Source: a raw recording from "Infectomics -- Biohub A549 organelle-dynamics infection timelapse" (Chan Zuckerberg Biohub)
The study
Live A549 human lung adenocarcinoma cells carrying fluorescent reporters are imaged over time by light-sheet fluorescence and label-free microscopy, with or without virus. With this marker the archive has 16 fields of Zika virus at MOI 5 (well B4) and 4 uninfected fields (well A4).

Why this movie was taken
It is one Zika field from a collection on organelle dynamics during infection; it was not chosen for what it shows. Left panel: green is G3BP1, a cytosolic protein that gathers in stress granules; magenta is pAL17, a viral infection reporter. From general knowledge, not the record, such flavivirus sensors are anchored in the endoplasmic reticulum and move into the nucleus once the viral protease cuts them. Right panel: phase, same field, one plane. 67 frames, 30 min apart, 3 to 36 h after infection (taking the archive's 'hours post perturbation' as the first frame); 0.227 µm per pixel. Fluorescence is a projection that may miss part of the cells' depth, shown at gamma 0.7 with fixed contrast; bright parts can saturate. Bleaching, drift and focus are uncorrected. Fields of one well may overlap, so they are not independent replicates.

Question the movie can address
Do G3BP1 distribution, reporter location and cell appearance change over time after Zika virus is added, and if so when and in which cells?

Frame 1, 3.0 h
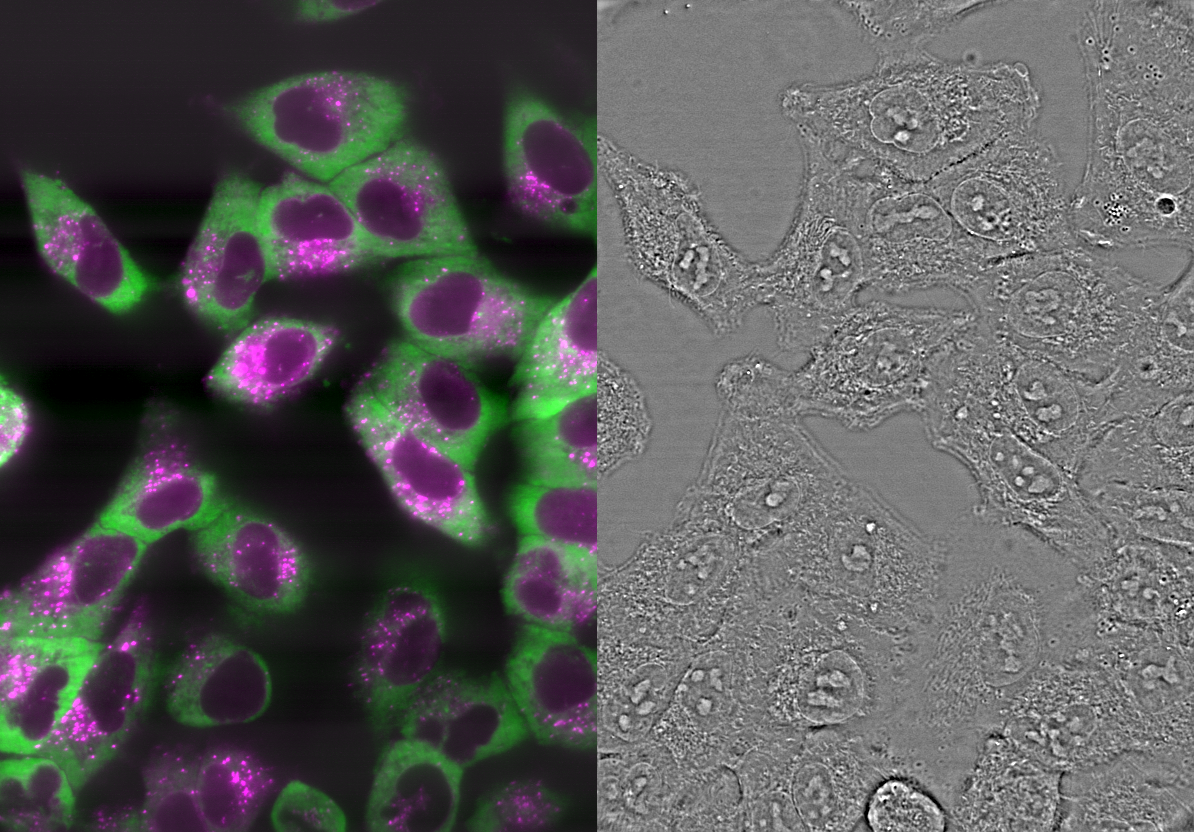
These A549 lung epithelial cells have probably just taken Zika virus in, and at 3 h they still look unstressed. Zika enters by endocytosis, and its RNA genome is translated at the endoplasmic reticulum into a polyprotein that the viral NS2B-NS3 protease helps to cut. Replication then remodels those membranes and makes double-stranded RNA, which can activate PKR and halt translation. Stalled mRNAs would normally gather with G3BP1 into stress granules, although other work shows that flaviviruses often suppress this.

Here G3BP1 is spread through the cytoplasm and left out of the nuclei, with no distinct granules, so there is no sign of a stress-granule response. The pAL17 reporter sits mostly in puncta clustered beside the nucleus, more like vesicles or aggregates than a smooth ER network; some may be reporter in lysosomes, but no marker here tests that. Nuclei already carry a dim, even pAL17 signal, so protease activity should be read as a rise above this baseline. Reporter load varies widely between neighbours, so each cell is best compared with itself.

Most cells are flat and spread, with clear nucleoli; one at the lower edge is rounded, either dividing or dying. Nothing yet shows which cells are infected.

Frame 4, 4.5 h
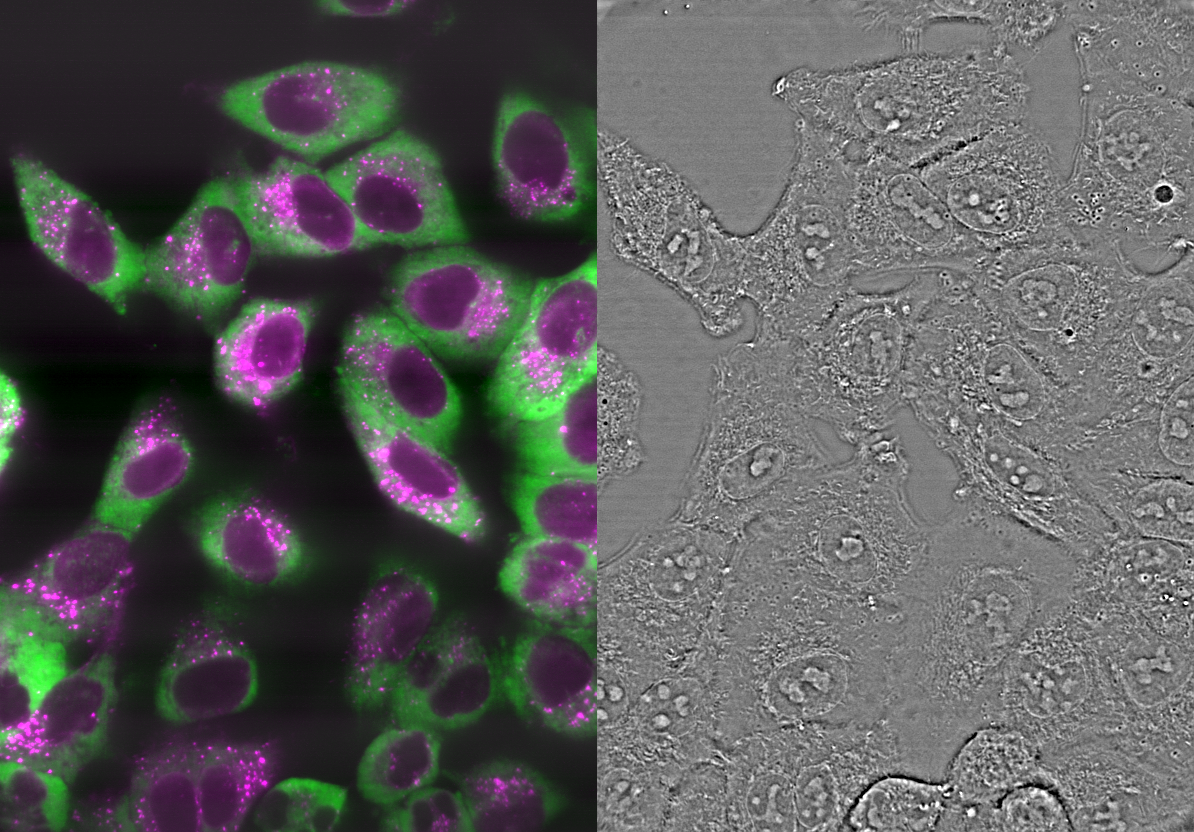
The cells are still cycling and moving, and nothing yet marks a response to virus. Near the lower edge, a cell that was flat at 3.0 h rounds up by 3.5 h, and its G3BP1 fills the cell body with no clear nuclear exclusion, as expected once the nuclear envelope breaks down. It has split in two by 4.0 h, and by 4.5 h its daughters have nuclei that again exclude G3BP1. The neighbour that was already rounded flattens instead of fragmenting, so death now looks unlikely.

Mitosis also mixes reporter with the nuclear contents, so pAL17 in a newly formed nucleus need not mean protease cleavage. In non-dividing cells, nuclear pAL17 stays near baseline while its puncta shift beside the nucleus, probably by ordinary vesicle traffic.

G3BP1 stays diffuse in cell bodies. The leftmost cell briefly shows G3BP1 specks along its ragged edge at 3.5–4.0 h; these are probably thin protrusions or blebs, not stress granules, and they largely disappear by 4.5 h.

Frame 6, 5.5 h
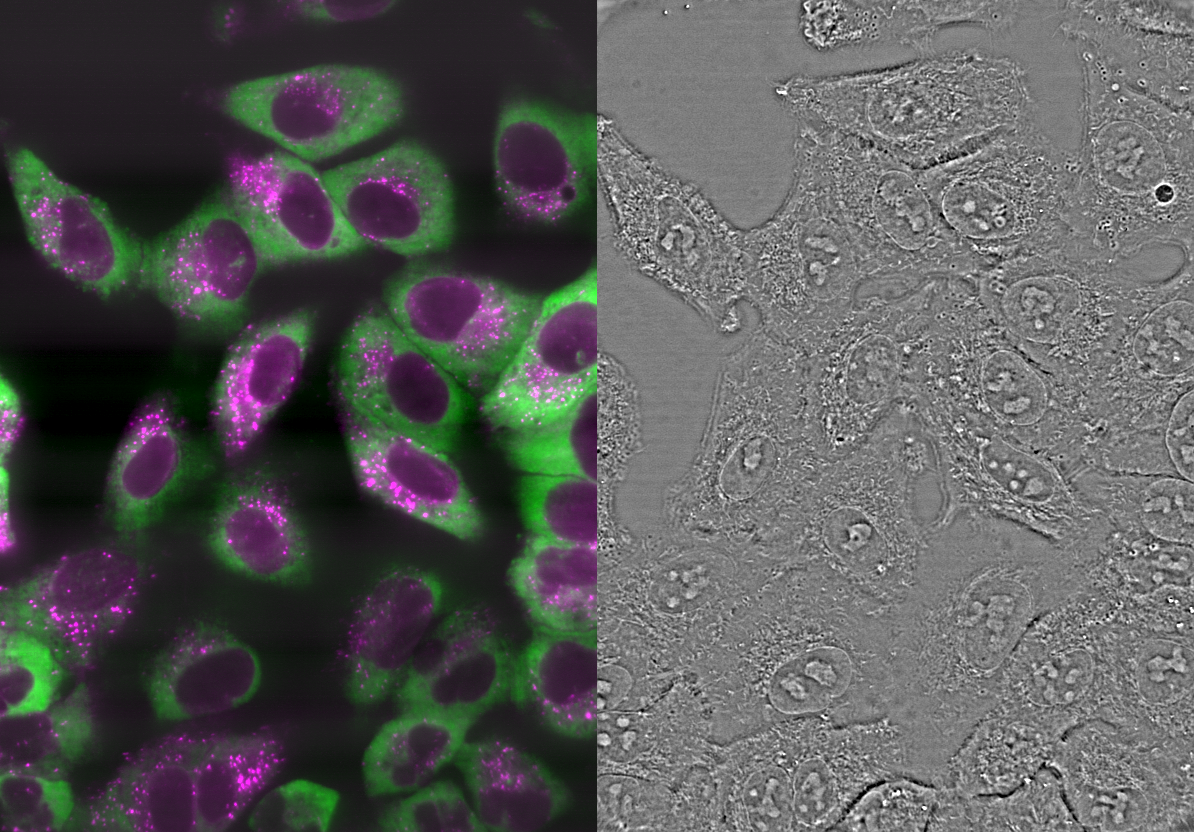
The infection is probably still in its silent early phase, with too little viral protease to register on the reporter. Nuclear pAL17 stays near its starting level in every cell that can be followed, and G3BP1 remains diffuse, so neither cleavage nor stress-granule assembly is evident. That fits early infection, but also uninfected cells or a response the virus is holding down.

What changes is ordinary cell mechanics. The reporter-rich cell in the middle of the field goes from compact at 4.5 h to spindle-shaped by 5.5 h, and its pAL17 puncta string out beside the nucleus along the new long axis. Cytoskeletal remodelling probably carries these vesicle-like bodies with it. The recently divided cells at the lower edge continue to flatten as they re-adhere.

Two nuclei, one in the cell to the left of this group and one to its right, contain a small patch of G3BP1. These are probably folds of the nuclear envelope holding cytoplasm, since the surrounding nucleoplasm still excludes G3BP1.

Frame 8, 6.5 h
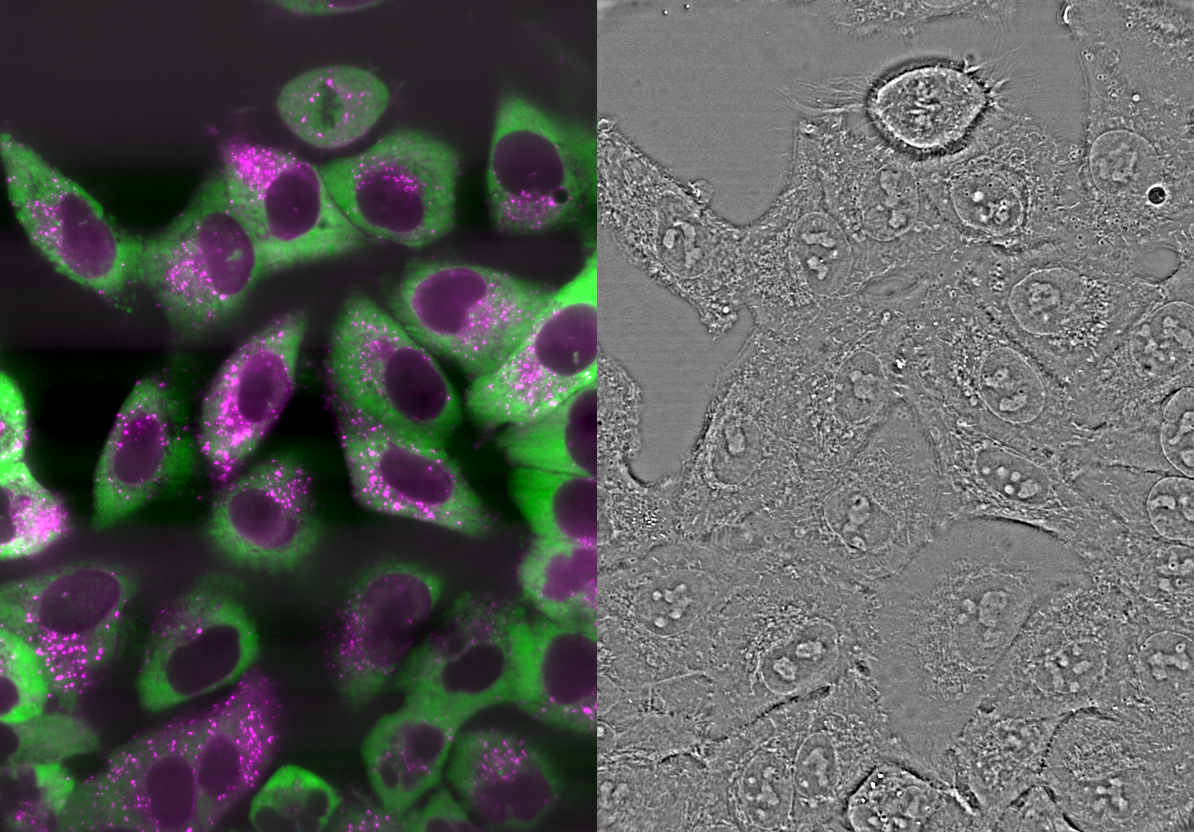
The uppermost large cell enters mitosis, so the population is still cycling more than 6 h after virus was added. At 5.5 h its nucleus excludes G3BP1. By 6.0 h the cell is pulling in its edges, its nucleoli are gone and G3BP1 has entered the nuclear region, so the envelope has probably broken down. By 6.5 h it is round and held by retraction fibres, with a G3BP1-free bar across its middle that is probably the metaphase plate. Its pAL17 puncta have scattered to both sides of the bar, which would share them between daughters.

In interphase cells, nuclear pAL17 does not rise and G3BP1 forms no granules, so neither viral protease activity nor a stress response is evident. Several cells below the middle of the field look richer in cytoplasmic G3BP1, but changes in cell thickness or focus could explain this. In the reporter-bearing cell at lower left, puncta that ringed the nucleus gather on one side, probably by transport along microtubules.

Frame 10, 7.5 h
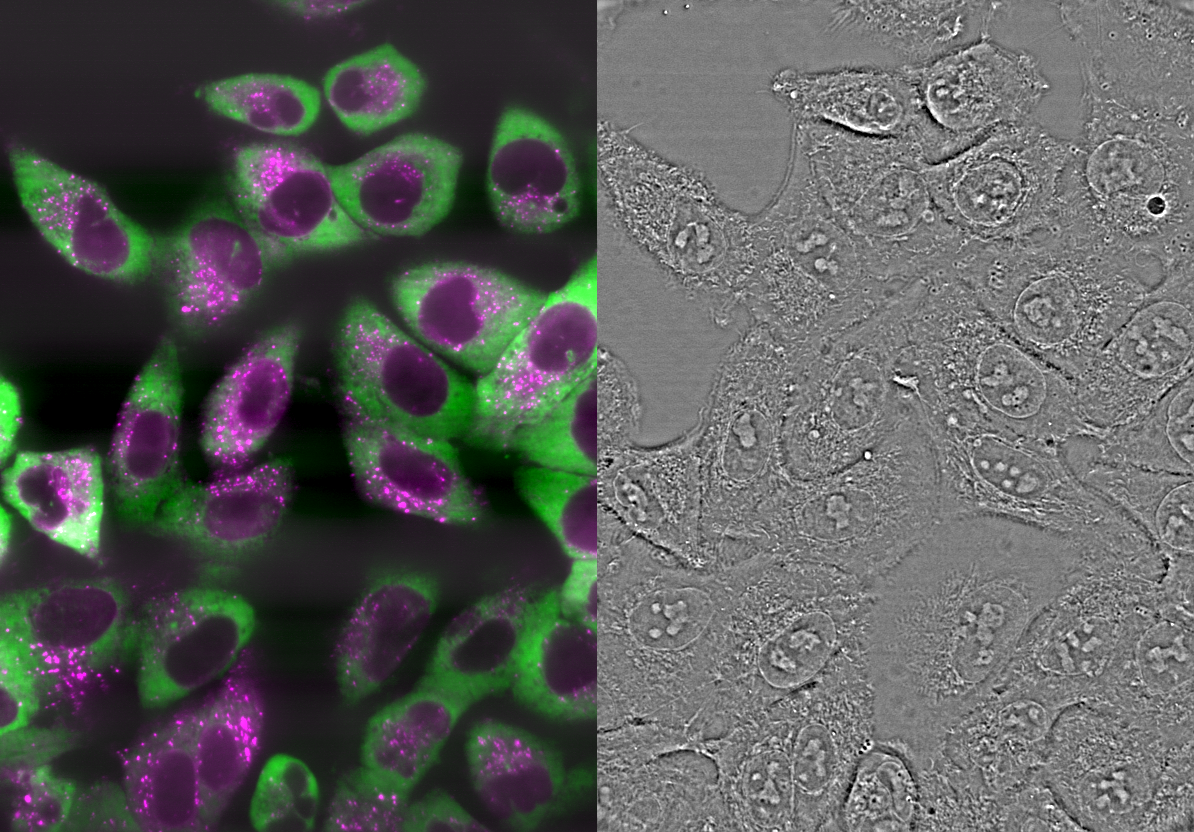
The uppermost cell completes mitosis, so the cell-cycle machinery still works here 7 h after virus was added. It goes from a metaphase-like state at 6.5 h to two joined daughters at 7.0 h, and by 7.5 h both are spreading with nuclei that exclude G3BP1 again, as expected once the envelope has resealed and nuclear import has resumed. Each daughter holds a cluster of pAL17 puncta beside its nucleus, which supports the earlier idea that scattering in metaphase shares them out. Their dim nuclear pAL17 may be reporter trapped during division, so it is not evidence of protease cleavage.

In interphase cells, nuclear pAL17 shows no clear rise and G3BP1 stays diffuse. The G3BP1 patch in one upper-left nucleus persists in the same place, fitting a stable envelope fold better than a passing condensate. The cell below the reporter-rich spindle cell extends toward its left neighbour, probably by ordinary protrusion.

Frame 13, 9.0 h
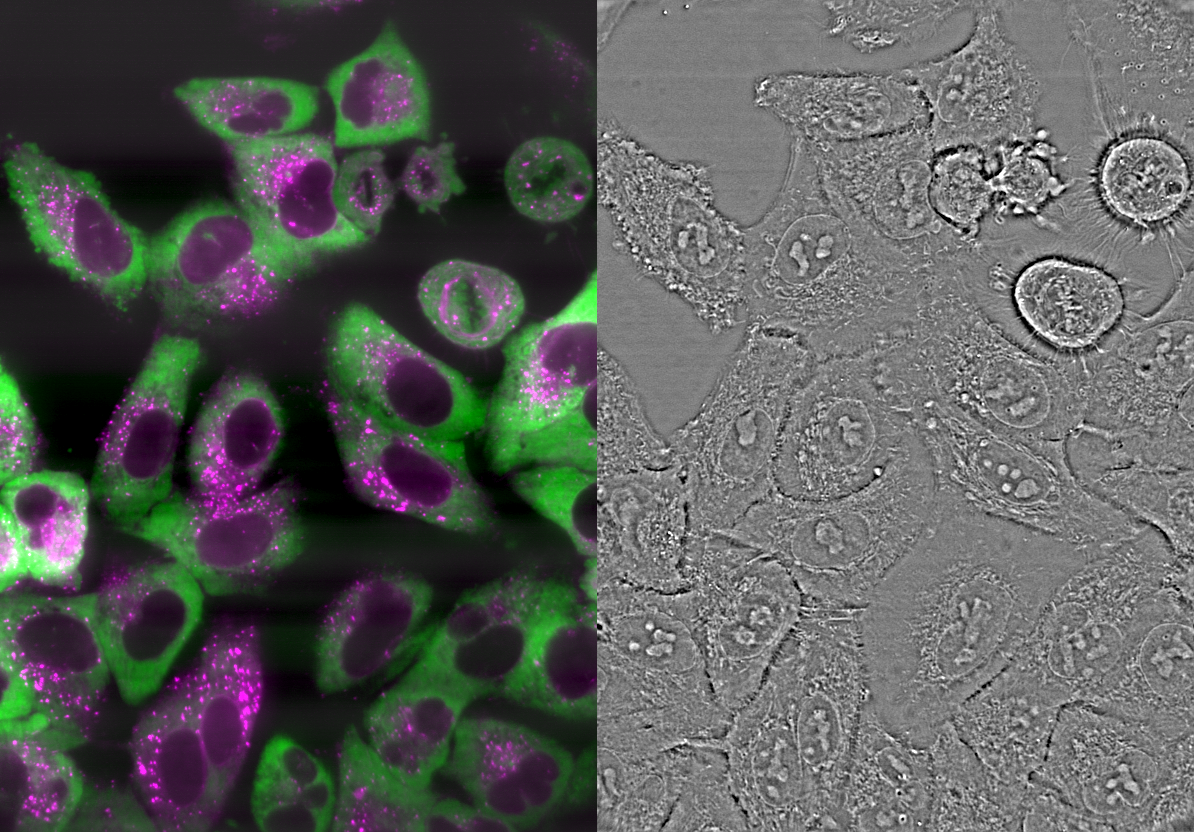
Three more cells in the upper right go into mitosis almost together, so division still proceeds 9 h after virus was added; three neighbours are too few to show synchrony. The cell below the recent daughters rounds by 8.5 h with a G3BP1-free central bar, probably its metaphase plate. By 9.0 h it has become two small, blebbing bodies, each with its own G3BP1-free bar. The blebs are probably from strong cortical contraction during cytokinesis, not apoptosis. Two cells to its right still have G3BP1-excluding nuclei at 8.5 h but are round by 9.0 h, held by retraction fibres. Their dimmer G3BP1 probably reflects a projection that samples only part of a taller cell.

The bright cell at the left edge contracts by 8.5 h, then partly respreads. Edge specks return in the leftmost upper cell, again likely protrusions or blebs. Interphase cells show no clear stress granules or sustained rise in nuclear pAL17. The upper-left nucleus keeps its thin G3BP1 streak through 8.0, 8.5 and 9.0 h, which fits a stable envelope fold holding cytoplasm better than a passing condensate.

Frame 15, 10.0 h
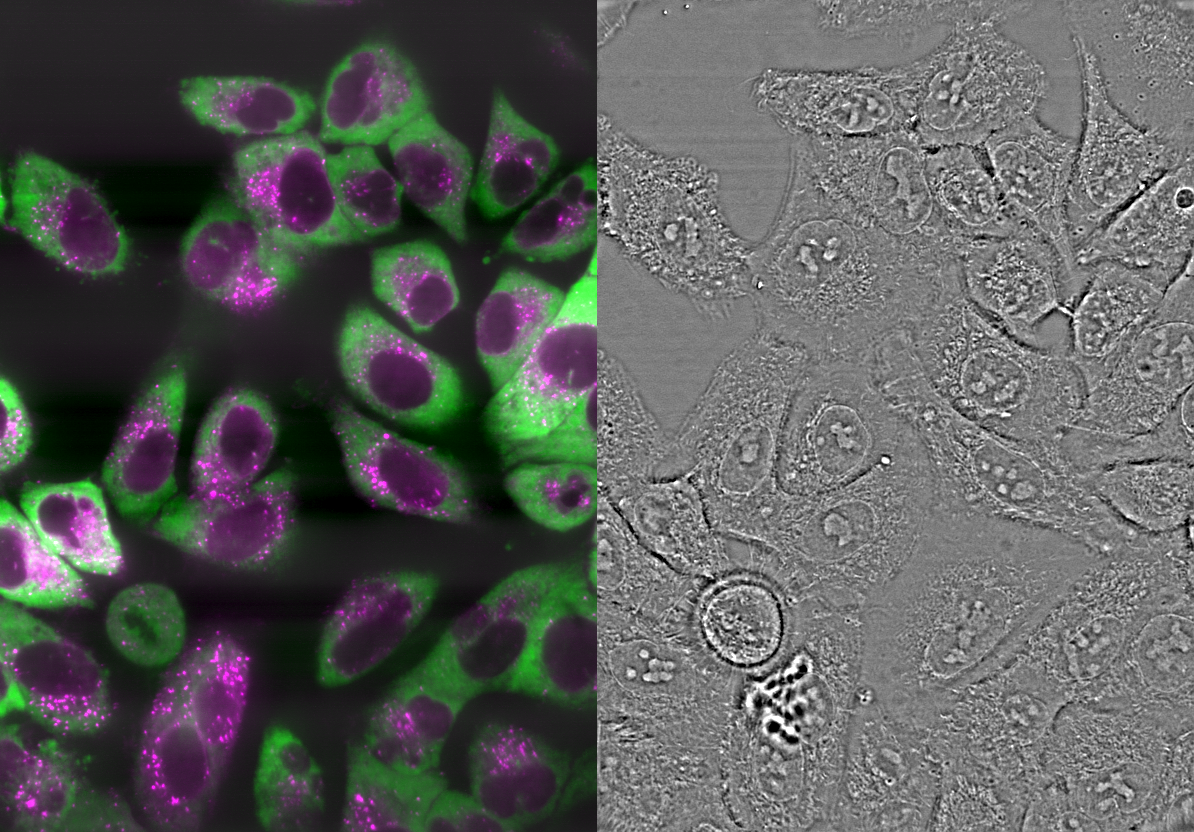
The upper-right mitoses all finish, so chromosome segregation and cytokinesis still work 10 h after virus was added. The pair that was blebbing at 9.0 h is flattening by 9.5 h, which supports cytokinesis over apoptosis. The two round cells to its right have each split by 9.5 h, still blebbing and joined, and by 10.0 h their daughters are spreading, with G3BP1-excluding nuclei and pAL17 puncta alongside.

At lower left another cell enters mitosis: at 9.5 h its nucleus is replaced by G3BP1-poor streaks radiating from a centre, probably a prometaphase chromosome ring, and by 10.0 h it is round with a G3BP1-free bar, consistent with metaphase. The high-contrast clump over the neighbouring reporter-rich pair of nuclei is probably debris, since the outline and nuclei beneath it persist; whether the pair is one binucleate cell or two close cells is not clear here.

Interphase cells show neither stress granules nor a clear nuclear pAL17 rise. The G3BP1 streak in the upper-left nucleus is still there, so the fold, if it is one, has lasted for hours.

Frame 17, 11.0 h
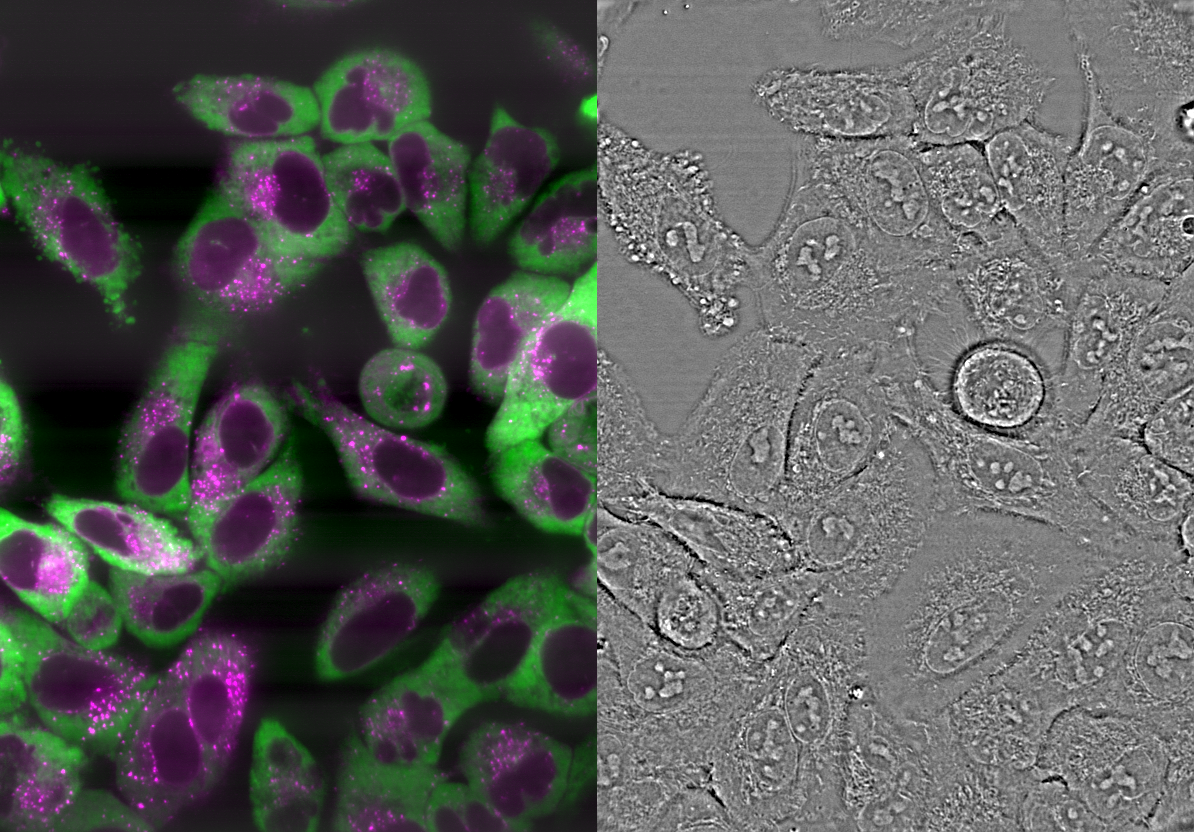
The cells keep dividing 11 h after virus was added. The lower-left metaphase cell splits by 10.5 h, and by 11.0 h one daughter is flat with a G3BP1-excluding nucleus while its sister stays small and round beside its neighbours, probably because it is slower to re-adhere. The cell above and to the right of the reporter-rich spindle cell enters mitosis: its clear nucleus gives way to a patchy G3BP1-poor area by 10.5 h, and by 11.0 h it is round, with pAL17 puncta flanking its probable chromosomes.

The leftmost upper cell narrows as G3BP1-containing blebs spread along its margin. They are more numerous than in earlier episodes, suggesting cortical contraction or membrane stress, but its nucleus and nucleoli persist, so death is not established.

A clump with G3BP1 signal appears mid-field at 10.5 h and is gone by 11.0 h, probably drifting cell remains. Interphase cells show no clear stress granules or rise in nuclear pAL17.

